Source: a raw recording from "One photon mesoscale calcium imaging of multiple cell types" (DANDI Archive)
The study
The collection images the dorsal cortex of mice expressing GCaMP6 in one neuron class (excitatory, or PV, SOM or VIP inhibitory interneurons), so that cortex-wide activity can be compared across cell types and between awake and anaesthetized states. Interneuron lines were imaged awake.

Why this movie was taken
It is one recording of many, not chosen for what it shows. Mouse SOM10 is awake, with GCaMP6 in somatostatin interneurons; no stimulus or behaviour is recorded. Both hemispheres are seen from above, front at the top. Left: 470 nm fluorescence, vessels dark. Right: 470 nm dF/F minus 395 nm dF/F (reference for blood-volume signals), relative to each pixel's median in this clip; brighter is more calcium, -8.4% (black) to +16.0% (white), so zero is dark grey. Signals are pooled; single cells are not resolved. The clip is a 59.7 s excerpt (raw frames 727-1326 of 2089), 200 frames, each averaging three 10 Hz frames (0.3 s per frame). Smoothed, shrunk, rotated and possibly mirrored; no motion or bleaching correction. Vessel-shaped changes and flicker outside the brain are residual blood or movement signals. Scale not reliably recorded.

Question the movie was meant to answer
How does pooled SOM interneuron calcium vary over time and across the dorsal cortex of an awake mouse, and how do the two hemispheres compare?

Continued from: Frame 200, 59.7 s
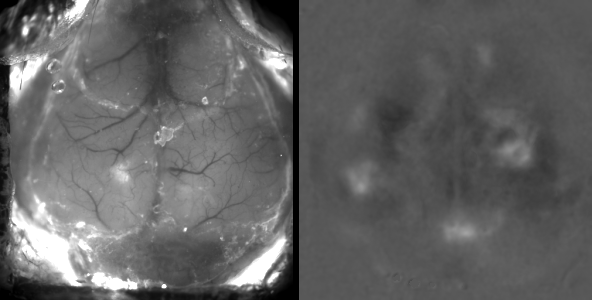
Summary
Somatostatin (SOM) interneurons inhibit pyramidal-cell dendrites. In other work, they are recruited by local excitation, inhibited by VIP cells and modulated by arousal. Here their pooled calcium moved between a recurring quiet map and selective regional bouts. Medial and sensorimotor sites began low (0–14.1 s), while anterolateral cortex rose briefly at about 3.0 and 4.8 s. Recruitment began abruptly in midline and probable visual cortex at 14.4 s, then moved into sensorimotor cortex by 16.5–18.0 s. Paired sensorimotor bouts followed at about 20.1–24.6 s and 32.7–49.2 s, the second with medial frontal cortex joining intermittently. Calcium sank from 50.1 s to a lull at 51.9–52.2 s that resembled the opening, then recovered piecemeal, led by lateral foci. Both lulls coincided with a motionless head, and both ended as the skull and vessels began to jitter slightly, so movement or the arousal that goes with it probably sets the common timing, with local input and VIP inhibition shaping each area. None of these inputs was measured. In V1, other work finds that locomotion raises baseline SOM activity before a gray screen but slightly lowers it in darkness (PMC5946730), so the effect may depend on area and context. GCaMP6 decay prolongs each bout, and residual blood signals may contribute; the movement itself is too small to create the broad maps.

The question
The movie answers this partly. Pooled SOM calcium varies over sub-second to multi-second times, in regional patterns rather than as one cortex-wide signal. The hemispheres usually share timing and map: after 14.4 s, matched left and right areas correlate at about 0.9 in most regions, but only 0.7 in probable barrel cortex. Their amplitudes differ, with the sensorimotor patch shown at right often stronger (beyond the display range at its lowest and highest) and at 59.7 s their patterns diverge. Anatomical side is uncertain because the image may be mirrored. One minute from one mouse, without behavioural records, cannot establish cause, typical coupling or a stable asymmetry.

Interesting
1. Stillness and movement go with different SOM maps: sensorimotor and midline calcium follows the slight jitter of the image (correlation about 0.8 in smoothed signals), whereas anterolateral cortex hardly does and was active while the head was still. Another SOM mouse in the collection (SOM15) shows nearly the same pair of maps; a third (SOM11) hardly jitters, so it cannot test this. I am fairly confident of the association, less of its direction, and jitter continued through the weak period at 26–32 s. Body and face video with pupil size would test it.

2. The right sensorimotor territory formed a rim around a low centre at 24.6 s, intermittently at 39.6–48 s and at 59.7 s. Weak input or local inhibition could explain it, especially since the last pit preceded the surrounding activity. I am confident of the pattern, but not its cause. Probable barrel cortex beside it sometimes stayed active as bouts ended (26.1–32.4 s) but dipped during the long bout (42.3–48 s), so areas may compete. Two-photon imaging of SOM and VIP cells there, with whisker video and blood-volume measurement, would test both.

3. The posterior midline spot flickered by several percent between 0.3 s steps once the head moved, but hardly changed while it was still, and reversed sign without a fixed relation to cortical activity. Movement of sinus blood or the overlying tissue is likelier than calcium; confidence is moderate. Motion correction, separate 395 nm traces and GFP-control mice would settle it.

